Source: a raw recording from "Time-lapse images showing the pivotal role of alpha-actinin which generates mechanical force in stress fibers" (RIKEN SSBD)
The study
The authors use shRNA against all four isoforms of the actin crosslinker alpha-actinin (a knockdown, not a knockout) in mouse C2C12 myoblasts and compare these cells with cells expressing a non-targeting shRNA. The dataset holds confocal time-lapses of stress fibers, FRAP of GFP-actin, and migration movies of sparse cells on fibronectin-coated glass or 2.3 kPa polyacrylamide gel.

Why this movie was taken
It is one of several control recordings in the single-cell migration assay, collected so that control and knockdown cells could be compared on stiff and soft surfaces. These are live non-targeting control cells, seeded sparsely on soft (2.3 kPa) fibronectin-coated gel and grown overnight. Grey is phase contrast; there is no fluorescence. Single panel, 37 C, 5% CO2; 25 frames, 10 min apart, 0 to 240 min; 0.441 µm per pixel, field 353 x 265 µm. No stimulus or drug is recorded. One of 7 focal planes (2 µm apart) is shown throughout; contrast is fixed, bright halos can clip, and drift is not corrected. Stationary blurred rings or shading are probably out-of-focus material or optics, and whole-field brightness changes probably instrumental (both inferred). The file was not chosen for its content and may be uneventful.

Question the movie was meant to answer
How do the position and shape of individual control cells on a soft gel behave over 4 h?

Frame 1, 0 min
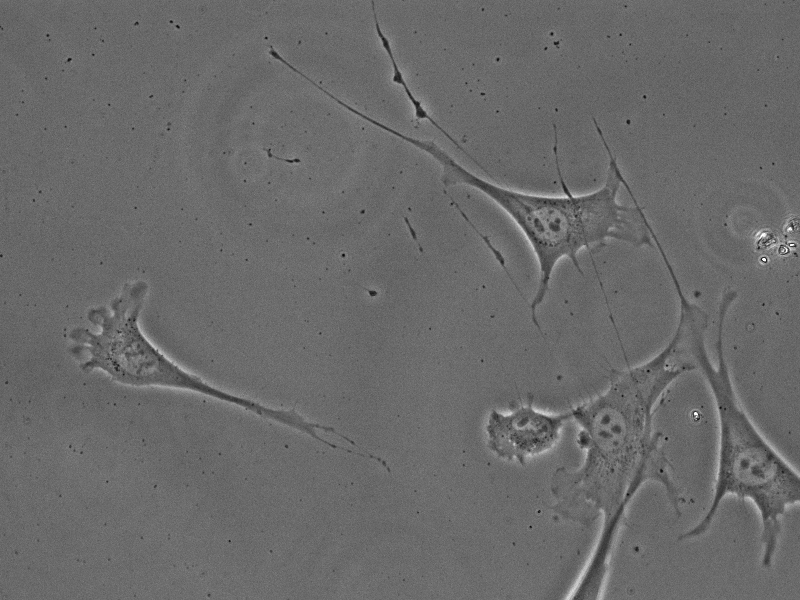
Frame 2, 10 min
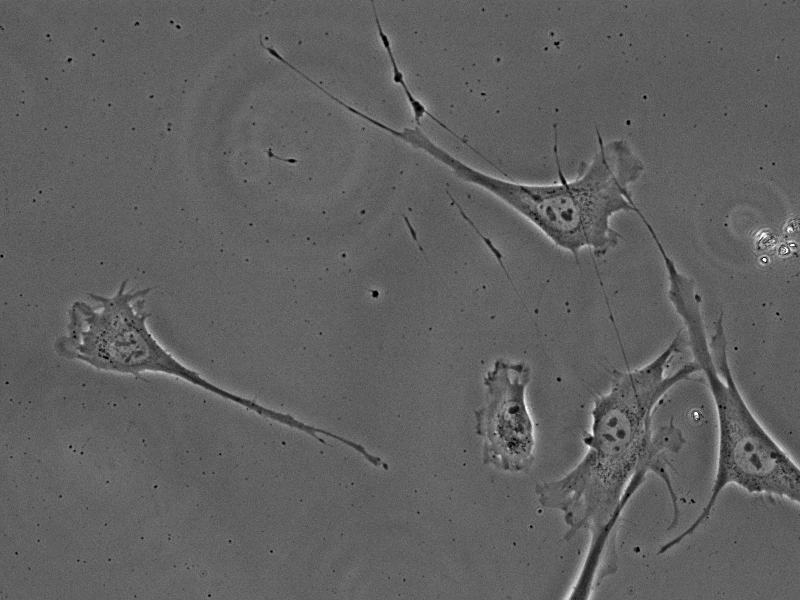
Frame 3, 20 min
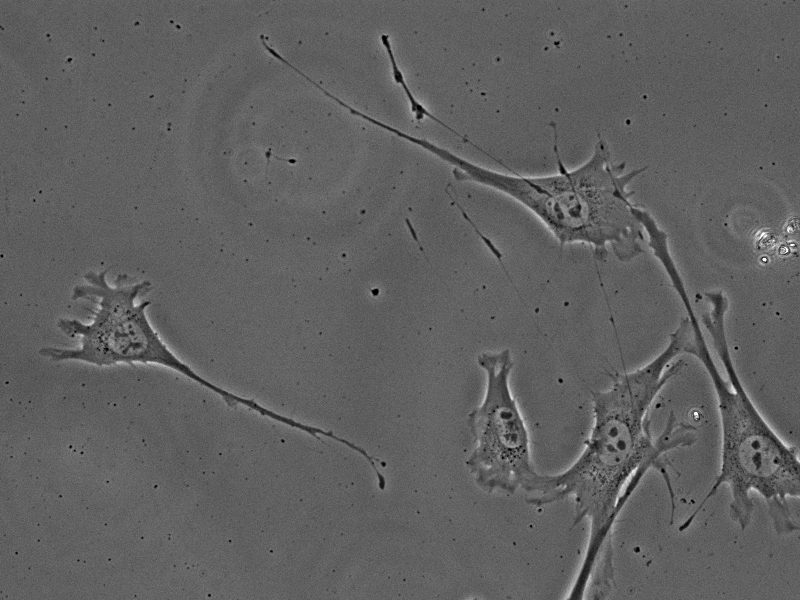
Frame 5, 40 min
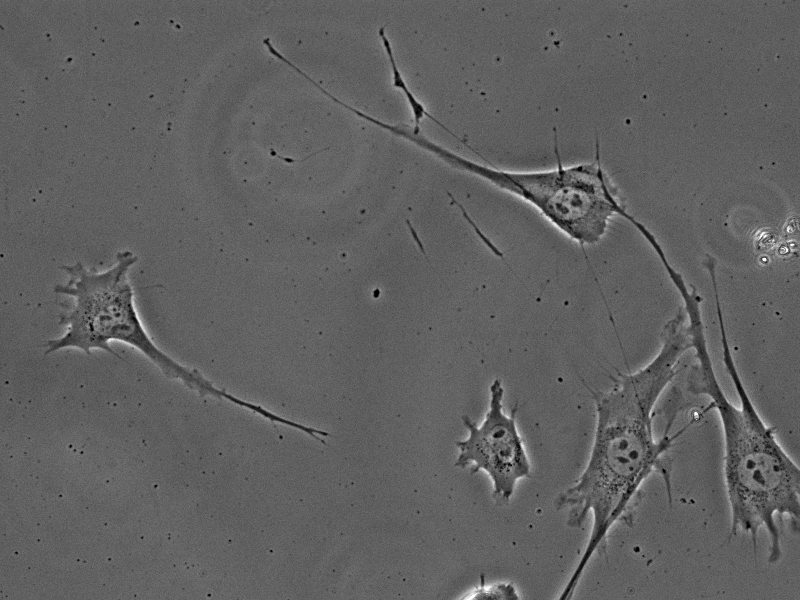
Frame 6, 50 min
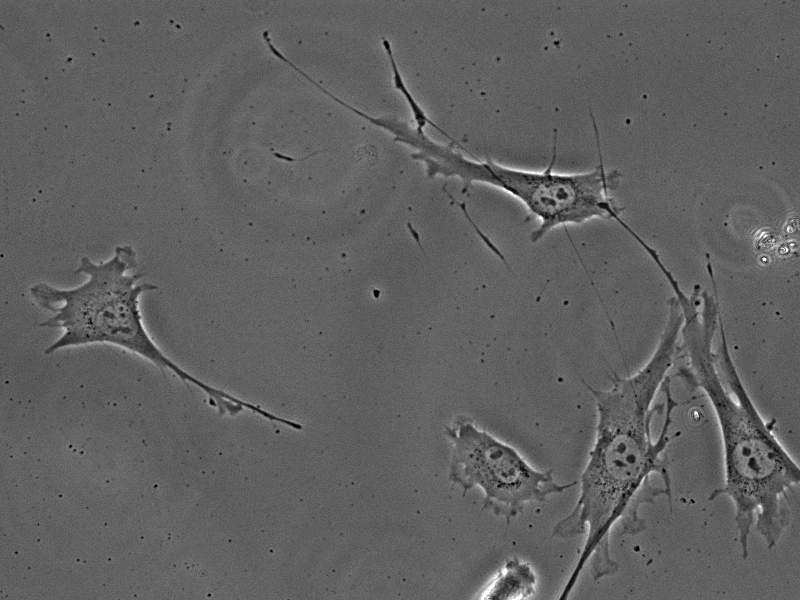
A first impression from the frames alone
The upper cell appears to clear the beaded strand it travels along, while the second strand survives. Seen: the beaded strand is present from 0 to about 120 min and is last recognisable as a dark line under or within the cell at 130 min. As the cell withdraws from that ground (140 to 180 min), the gel where the strand lay is bare, and it stays bare to 240 min. The second, lower strand, from which the cell let go by 130 min, remains in place to the end. The notes treat the first strand only as a possible guide. Inference: the cell may retrieve, internalise or strip it, so crawling would consume the track instead of just reading it. A dark, thick process on the same cell at 220 to 240 min could be gathered strand material, but this is a guess. Known: migrating cells can leave membrane and matrix remnants on a substrate, and later cells can respond to them.

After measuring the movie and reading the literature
Strand disappears as a crawling cell passes
In one movie, a muscle precursor cell crawled over a dark beaded strand on a soft gel and the ground was bare once its rear had moved on; the strand may have been pulled away with the cell, but how it was removed was not tested.

The tests that would settle the cause, a label on the strand and the other focal planes, could not be run. What follows is one event in one cell.

Crawling cells leave strands behind them, and other cells meet these. Here a control myoblast on soft gel moves along a thick beaded strand, and the ground is bare afterwards. Of 3 strands that I could follow against this cell, 2 left their place and 1 stayed.

The loss is real. Contrast along the strand's course is 66-87 grey levels until 120 min and 2-8 from 160 min to the end, against 5.5 +/- 1.5 on bare gel; the lower strand is found in every frame. Drift is at most 0.3 px in a cell-free area, and a nearby speck stays sharp through frame 21. The movie shows one chosen plane of seven with a 10 min interval. That could hide a strand lifted out of focus, or the act of removal, but not fake the loss from the gel surface. The field edge cuts off part of the cell.

The timing hints at a cause. A dark line persists to 140 min, at 150 min a branched tail trails from the rear on the strand's old course, and ten minutes later it is gone and a dark clump sits at the rear. I favour pulling, at about 50%. The clump may become the thick process of 220-240 min, but it is broken into similar pieces at 170-190 min and its area varies several-fold, so this is a guess.

Several results speak against a simple story. The strand moves and sprouts spurs, so it may be a living arm that was merely retracted. A short rod without visible cell contact also dwindled or shifted, and the lower strand lost contrast after the cell let go of it. Elsewhere in the dataset a shed arm rounds up with no cell crossing it, and an arm along which a cell ran was later withdrawn. Dark looks alone do not identify strand material, because retracting arms are dark too. There is no clear repeat in five other movies, and one ambiguous case.

The nearest paper I opened, PMC10431708, shows that cancer cells follow fibroblast tracks and erase them by clathrin-dependent uptake. That cells remove tracks is therefore known. What is left is a bulk, abrupt loss of a thick strand under a myoblast, with untested cause. I could not find the source paper. This is a modest new case of a known kind.

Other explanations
1. Live arm, the cell's own or continuous with it, simply retracted: about 30%. For: moving tip, spurs, inner end shifting with the nucleus; in control 0207_11 a cell runs along another cell's arm, with a dark line over its body, and the arm later withdraws; in knockdown 0207_1 a shed arm shortens and rounds with no cell crossing it. Against: the strand at first runs out of the field away from this cell.
2. Endocytic erasure under the cell: about 10%, possibly together with retrieval. For: published for fibroblast tracks. Against: dark line still present late, abrupt final loss.
3. Withdrawal by a cell above the field: about 8%. For: the strand reached the field edge at 0-10 min and a thread did so again at 120 min. Against: the dark line is with the cell at 130-150 min.
4. Floating off, focus or processing: about 2%. For: only one of 7 planes is shown. Against: the specks stay sharp and drift is negligible.

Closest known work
Nearest, opened: PMC10431708 (passages). Fibroblasts leave membranous, sometimes pearled tracks; cancer cells follow them, and the tracks progressively disappear below them by AP-2/clathrin- and actin-dependent uptake ('read and erased'). Same: strand, following cell, removal. Different: other cell types, thin tracks without F-actin, progressive endocytic loss. Left as possibly new: bulk loss of a thick strand at rear retraction of a myoblast, one event, mechanism untested.
Not opened, abstracts only: PMC9023195, PMC9786993, PMC11473597, on migrasomes and their release, uptake or transfer; same general class, smaller objects.
Opened passages: PMC11347286, source group's review; no overlap seen.

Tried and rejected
Drift and focus were tested and rejected for frames 17-21. A first path for the lower strand was misplaced, giving about 10, and was replaced. The path for the thread below the cell and the path for the thread in control 0207_11 missed their targets and are not used. Conserved dark area was tried as evidence that strand and clump are one body: the 388 px match stands against a series that varies several-fold, so it is not relied on. Control against knockdown was not compared, for lack of crossings.

